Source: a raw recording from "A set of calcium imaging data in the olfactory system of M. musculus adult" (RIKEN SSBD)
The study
The authors use in vivo two-photon GCaMP imaging at several stages of the adult mouse olfactory system, comparing activity during nasal airflow (natural breathing, artificial sniffing or continuous flow) and during odors at several dilutions.

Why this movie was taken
It is one of many odor recordings, scanned as a narrow strip at about 28 Hz to follow single sniff cycles. The mouse is tracheotomized; artificial sniffing runs at one cycle per 0.6 s (inferred). GCaMP3 (brighter when calcium rises) is imaged in olfactory bulb mitral/tufted cells, probably their dendrites in glomeruli (inferred). The odor is benzaldehyde 1:100 (inferred from the label), given for 12 s; stimulus times are not recorded, and onset is estimated at about 55 s, so offset at about 67 s. Both panels show the same 493 x 24 µm strip. Top: fluorescence, gray. Bottom: blurred dF/F against 48-53 s: black no change, red +30%, yellow +80%, white +150% or more, blue -25%, cyan -50%. There are 265 frames, 0.105 s apart, each averaging 3 scans, covering 48.0 to 75.8 s of 81 s. Motion and bleaching are not corrected. No sniff trace is available.

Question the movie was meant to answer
Does fluorescence along the strip change around the odor period or with the sniff cycle, and if so where, when and in which direction?

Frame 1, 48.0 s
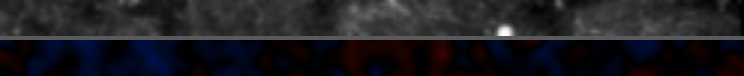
The tissue is the olfactory bulb of a living mouse, where sensory axons from the nose that share one odorant receptor converge on a glomerulus and release glutamate onto mitral and tufted cell dendrites. Spikes and synaptic input let calcium into those dendrites, and GCaMP3 brightens; periglomerular and short-axon cells can restrain both the axon terminals and the dendrites. Because the trachea bypasses the nose, artificial sniffs alone drive nasal air, so each 0.6 s cycle can deliver odor and probably some mechanical stimulation to the sensory neurons. The experiment asks which glomeruli benzaldehyde excites, which it suppresses, and whether calcium follows each sniff.

Now, about 7 s before the estimated odor onset, the bulb is at rest. Diffuse, mottled GCaMP3 patches separated by dimmer gaps fit dendritic tufts in neighbouring glomeruli, though the strip is too narrow to outline any whole one. A compact, very bright body beside a dim gap is perhaps a soma or an overfilled, unhealthy cell; its brightness alone does not show activity. Calcium departs only weakly from baseline, slightly up in the central neuropil and slightly down in several flanking stretches, which could be sniff-driven fluctuation or noise; one frame cannot separate them.

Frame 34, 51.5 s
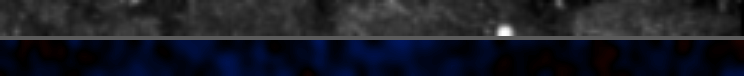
The bulb is at rest but not silent: its glomerular regions carry a small calcium rhythm at the sniff rate, without any odor-sized response. The central neuropil swings by about 4% either side of baseline once every 0.6 s, peaking at 48.7, 49.3, 49.9, 50.5 and 51.1 s. The small patch and the region beside it, on the side of the central neuropil away from the very bright body, swing by about 3%, up to 0.1 s later. The neuropil beyond the dim gap swings by only 1-2% and in nearly the opposite phase, so it rises faintly while the central neuropil dips.

Airflow alone probably drives this. In other mice, olfactory inputs and mitral/tufted cells lock to sniffs without added odor, at least partly because sensory neurons are mechanosensitive [PMC7378796], although residual room odor could contribute. A tissue pulse is less likely, because the bright body moves by less than 0.1 µm with the rhythm and the regions are out of phase.

The slight dip now is one trough of this rhythm and should not be read as benzaldehyde suppression. The very bright body shows no clear calcium change.

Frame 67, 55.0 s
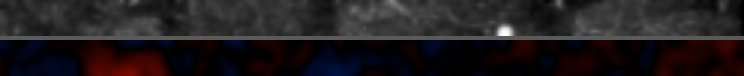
Calcium now rises in one small patch of glomerular neuropil, to about 30% above baseline in its core, and it could be the first sign of an odor response. The patch lies two regions from the central neuropil, on the side away from the very bright body. Averaged over the patch, calcium was at baseline 0.1 s ago and is 10% up now. Its resting sniff rhythm had carried it 7% below baseline at 53.8 s and slightly above at 54.1 s, so the new rise is abrupt and slightly larger than most of those swings.

The region between it and the central neuropil rose by about 9% at 54.1-54.2 s, close to a sniff peak, and has fallen again, so this was probably a resting sniff response and not an odor response.

Because odor onset is only estimated at 55 s, one strong sniff remains a possible cause; persistence over the next sniffs would favor benzaldehyde. The central neuropil keeps swinging by 3-5% with each sniff, and its slightly low value now is a trough, so there is no odor suppression there yet.

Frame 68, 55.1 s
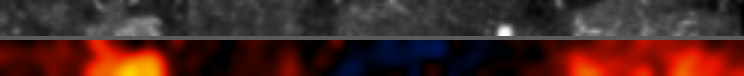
Benzaldehyde input has probably reached the bulb: two separated stretches of glomerular neuropil gain calcium together within about 0.1 s. The small patch that was about 30% up climbs to roughly 70-80% in its core. The neuropil beyond the dim gap next to the very bright body, barely raised a moment ago, jumps to about 30-50% in its strongest spots. Both also brighten in the raw GCaMP3 signal.

A rise this steep fits a volley of sensory glutamate depolarizing mitral/tufted dendrites, probably during one inhalation. The small patch leads slightly, perhaps because its receptor neurons are driven harder or reach threshold sooner.

The neuropil between them rises only faintly, and the central neuropil dips weakly, no more than before the odor, so inhibition cannot be claimed. This selectivity, with the bright body staying in place, argues against tissue movement as the main cause. Whether the calcium holds or falls between sniffs is still open.

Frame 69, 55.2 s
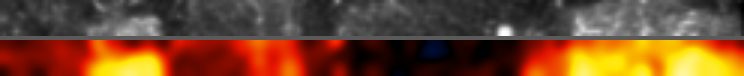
The odor volley is still building and now recruits a third stretch of the bulb. The neuropil beyond the dim gap, 30-50% up a moment ago, reaches roughly 80-110% and catches up with the small patch, whose core is near 100%; both also brighten in raw GCaMP3. The small patch's lead was therefore brief, which fits slightly different arrival or threshold of receptor input better than a lasting difference in strength.

The region between the small patch and the central neuropil, faint before, climbs to about 30-50%. Its increase is strongest on the side away from the small patch, so blur from that patch is unlikely to explain it. These dendrites probably receive weaker or later input, either from less sensitive receptor neurons or through lateral excitation.

The central neuropil's weak dip shrinks toward baseline, further weakening any case for odor suppression there. No region has begun to fall, so sniff-by-sniff decay cannot yet be judged.

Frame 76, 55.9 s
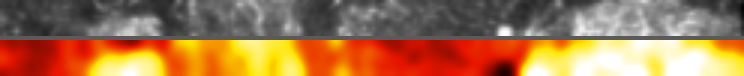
The odor volley now engages nearly the whole strip, but glomerular regions differ in speed and strength. The neuropil beyond the dim gap climbs fastest, to about 145% on average and to the scale's ceiling in places by 55.6 s, then sags slightly. The small patch levels off near 120% from about 55.4 s. Since it led but is now overtaken, its early start does not show that its receptor neurons were driven harder, as I suggested at 55.1 s.

Other regions rise in two waves about half a second apart. In the region between the small patch and the central neuropil, the half nearer the central neuropil reaches about 80% at 55.5 s, dips to 72% and climbs again to 90%. The central neuropil reaches 21% at 55.4 s, pauses, then rises to about 34%. The dim neuropil at the strip's end reaches 20-28%. The second wave probably comes from the next sniff, although slow lateral excitation could add to it. In the central neuropil it is excitation, not suppression.

Calcium falls only slightly between the two waves, so GCaMP3's slow decay and lasting input bridge the sniffs and the second response builds on the first. The very bright body stays near baseline, consistent with an unresponsive, overfilled cell, or a saturated one.

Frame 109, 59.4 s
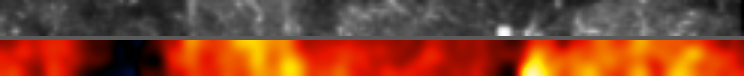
Benzaldehyde should still be flowing, and the glomerular responses now decline at very different rates while most of them pulse with each sniff. The small patch loses its response: from a 120% peak at 55.5 s, calcium falls by half by about 57.0 s and to a tenth by 57.8 s. The fall is smooth, without sniff peaks, which fits nearly complete loss of drive, with the indicator's decay setting part of the slope.

The neuropil beyond the dim gap peaks every 0.6 s, at 145, 127, 110, 93, 78 and 69%, with troughs falling to about 40%. Its envelope therefore declines for about 3 s, though the spot beside the very bright body stays near 85%. The region between the small patch and the central neuropil also pulses as it weakens, nearly out of step with the gap side, and the central neuropil swings between about 20 and 35%.

The sag at 55.9 s was thus a trough between sniffs. Such local differences argue against declining odor alone. In other work, direct receptor neuron input accounts for most of the drive and much of its diversity between glomeruli, and its transmitter release adapts, builds or is suppressed over repeated inhalations [PMC8578712]. Receptor adaptation and interneuron inhibition are likely causes here, but inseparable.

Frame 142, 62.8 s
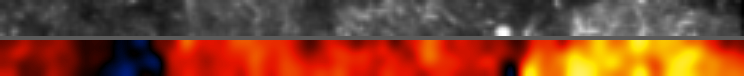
While benzaldehyde is probably still flowing, most of the bulb strip settles into regular sniff-by-sniff calcium cycles. The neuropil beyond the dim gap swings between about 30-37% and 63-70% every 0.6 s around a steady mean near 50%; the bright spots now, near 100%, are one sniff peak, not a recovery. Its spot beside the very bright body keeps falling, from about 80 to 60%, with little pulsing. The region between the small patch and the central neuropil peaks about 0.25 s earlier in each cycle, nearly opposite in phase, as its inner half slides from about 60 to 48% on average. The central neuropil swings around a steady 33%. Regions this far out of step cannot share one tissue movement; their receptor neurons, or local inhibition, probably act at different sniff phases.

The small patch does not cycle visibly. It slips slowly below rest, by about 4% on average and 10% in its darkest part. It has lost most of its resting sniff rhythm, so withdrawal of that ongoing drive could lower it below rest. In other work, suppression of mitral/tufted dendrites depends on bulb circuits and persists without presynaptic GABA-B inhibition [PMC8578712], so local inhibition is plausible. Slow focus drift or bleaching could add to so small a fall. The slight negative edge of the bright body fits a small tissue shift, not suppression.

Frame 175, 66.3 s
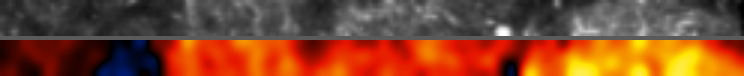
Near the estimated end of the odor, most of the bulb strip holds a steady pattern of sniff-locked activity. The neuropil beyond the dim gap still swings between about 35% and 65-70%, with peaks growing slightly to about 75-78% by 65.8-66.4 s, so its dendrites probably receive strong, renewed sensory drive at every sniff. The central neuropil swings around 30-34%. The region between it and the small patch weakens only slightly: its outer half stays near 35% on average and its inner half goes from about 48 to 42%. The spot beside the very bright body keeps declining, from about 60 to 45%.

Each region keeps its own place in the 0.6 s cycle. After a gap-side peak, the dim neuropil at the strip's end peaks about 0.2 s later, the region beside the small patch about 0.35 s later and the central neuropil about 0.43 s later. The strip's end swings between about 11 and 24%; these are sniff responses, not noise. Different receptor latencies or locally timed inhibition could set this order, and without a sniff trace it cannot be tied to inhalation.

The small patch lies about 6% below rest, up to 12% in its darkest part, still almost without sniff pulses. Its border with the excited neighbour is fixed. Lost sniff drive or sustained inhibition fits, though slow focus drift is not excluded.

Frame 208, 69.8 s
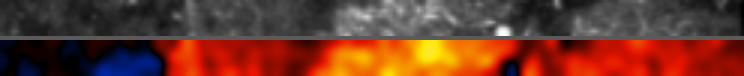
The odor has probably just ended, and the glomerular regions respond in different directions. The last odor-driven sniff peaks pass along the strip in their usual order: the strip's end at 66.5 s, the region beside the small patch at 66.9 s and the neuropil beyond the dim gap at 67.1 s, with a final, larger peak near 90%. The next sniffs bring no comparable response. The strip's end falls to rest by about 67.7 s, the gap-side neuropil drops to about 40% and then toward 26%, and its spot beside the very bright body falls from about 48% to below 10% before starting to recover.

From about 67.2 s the central neuropil instead gains calcium, from about 30 to 60% by 68.4 s, with hot spots near 90%. It rises nearly smoothly, losing its sniff swings. This off-response could reflect release from inhibition that had capped these dendrites, or recovery of receptor neurons that had been overdriven or antagonized. Other work found rare off-responses in neurons around glomeruli and in glomerular regions [PMC3578271].

The region between the small patch and the central neuropil splits: its inner half falls to below 20%, while its outer half stays near 30-40%, so it may span two glomeruli. The small patch is about 9% below rest, so its depression outlasts the odor and does not require continued drive beyond the dim gap.

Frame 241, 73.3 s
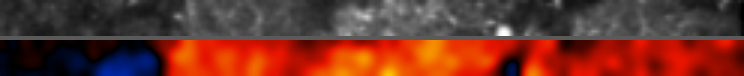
The bulb has not returned to rest several seconds after the estimated odor offset. The central neuropil's off-response fades only slowly, from about 55 to 45% above baseline, with brighter spots around 70%. GCaMP3 let the small patch fall far faster at 56-58 s, so these dendrites are probably still being driven, by lingering odor, receptor neurons that keep firing, or recurrent dendritic excitation. They no longer show the clear sniff swings they had at rest and during the odor, so the continuing drive looks more tonic than sniff-timed.

The neuropil beyond the dim gap still follows the sniffs, swinging between about 20 and 34%. Its spot beside the very bright body, almost at rest at 68 s, has regained calcium to about 30-40%.

The region between the small patch and the central neuropil also regains calcium, its outer half reaching about 52% and its inner half 34% at 72.1 s, then dropping within half a second. This slower, irregular wave rides over weak sniff pulses, and its neighbours do not follow, so it is probably local network activity, not tissue-wide movement. Because both halves rise and fall together, the two-glomeruli split I inferred at 69.8 s is weaker.

The small patch stays about 11% below rest, with darkest parts near 15-18%. Lost sniff drive or prolonged inhibition would fit, but focus drift remains possible.

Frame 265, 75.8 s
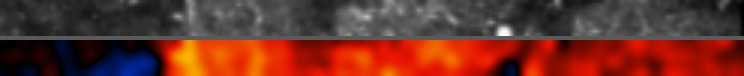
Several seconds after the estimated odor offset, the neuropil beyond the dim gap still follows the sniffs, and its neighbours mostly do not. Gap-side calcium peaks at 73.7, 74.3, 74.9 and 75.5 s, close to 0.6 s apart, reaching about 38-45% and falling to about 20% between peaks. These dendrites were almost unmodulated before the odor, so lingering odor or increased excitability probably makes their resting sniff responses larger.

The region beside the small patch behaves differently. Its outer half rises from about 33 to 59% and stays high from 74.0 to 74.6 s, through a full gap-side peak and two troughs, then falls and begins another rise by 75.7 s. This slow wave is not the partner of single gap-side sniff peaks. Only a weak sniff ripple beneath it runs roughly opposite to the gap side. The wave is probably local network activity; its cause is unknown, and stable borders make tissue movement less likely.

The central off-response fades from about 43 to 34% and shows no clear sniff swings, although its sniff rhythm was clear before the odor. The small patch stays about 10% below rest, darkest parts near 15%, also without clear sniff pulses. Thus the odor has changed, for several seconds, which regions follow airflow.

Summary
In the olfactory bulb, receptor neurons sharing one odorant receptor excite mitral/tufted dendrites within a glomerulus, while local interneurons restrain them. GCaMP3 reports the resulting dendritic calcium. From 48 to 55 s, small swings of 1-4% followed a 0.6 s rhythm, strongest in the central neuropil. At 55.0-55.2 s, near the estimated benzaldehyde onset, calcium rose steeply in the small patch and in the neuropil beyond the dim gap, then in the region beside the small patch; the central neuropil followed in two steps at 55.3-55.9 s. The gap-side neuropil peaked near 145% on average. The small patch fell by half by 57.0 s, was near rest by 58-59 s, then slipped slowly to about 10% below it. Most other regions settled by 59 s into standing elevations with a pulse at every sniff, each region at its own phase. Around 67 s, near estimated offset, the sniff peaks shrank or ended, the strip's end returned to rest, the gap-side neuropil dropped to about 40% and then below 30%, and the central neuropil rose to about 60%. Receptor adaptation, interneuron inhibition and release from it probably shaped this, but GCaMP3 in these dendrites cannot separate them. The central, gap-side and intermediate regions had not returned to rest by 75.8 s.

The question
Yes, fluorescence changes both around the odor period and with the sniff cycle. Around the odor, increases start at 55.0-55.2 s, the small patch loses its response by about 58 s, and opposite changes occur at 67.0-68.5 s. Three repeat trials of the same strip show the same regional sequence, with onset at 55.0-55.4 s and the central rise near 67.3-67.7 s, so attribution to benzaldehyde is strong, although stimulus times are not recorded and no blank trial was compared. The sniff rhythm is also clear. During the odor, calcium cycles every 0.60-0.61 s, by about 17% either side of the mean beyond the dim gap, 8-12% in the region beside the small patch, and 5-6% in the central neuropil and at the strip's end. After a gap-side peak, the strip's end peaks about 0.2 s later, the region beside the small patch 0.35 s later and the central neuropil 0.43 s later, much the same in the repeats. With no sniff trace, these phases cannot be tied to inhalation. The weak depression of the small patch is less secure: it was 4-9% in two repeats and about 25% in a third, where most of the strip sank as well. In-plane shifts stayed within about 1 µm, but focus is unmeasured.

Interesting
1. The first patch to respond falls silent within about 3 s and loses most of its resting sniff rhythm, even after the odor. Its receptor neurons may be adapted or overdriven, or its dendrites inhibited, which would let a glomerulus signal mainly odor onset. The fall and lost rhythm are clear; the small drop below rest could be lost ongoing drive, inhibition or drift. Test: image receptor axon terminals at lower odor concentrations, add a structural red marker, and block GABA receptors locally.

2. The central neuropil gains calcium as its gap-side neighbour collapses, and loses its sniff swings. It may be released from lateral inhibition, or its receptor neurons may recover from overdrive or antagonism. The rise repeats across trials; its cause is uncertain. Test: image receptor axon terminals at several concentrations, and see whether the rise tracks recorded valve closure.

3. Neighbouring regions pulse at different sniff phases during the odor, nearly opposite on the two sides of the central neuropil, and the central neuropil peaks later in the cycle relative to its neighbours than it did at rest. Timing within a sniff could therefore carry odor information beyond response strength. The phase differences are certain; their origin in receptor latency or inhibition is not. Test: record the sniff trace, compare receptor terminals with dendrites, and change the sniff period and odor concentration.

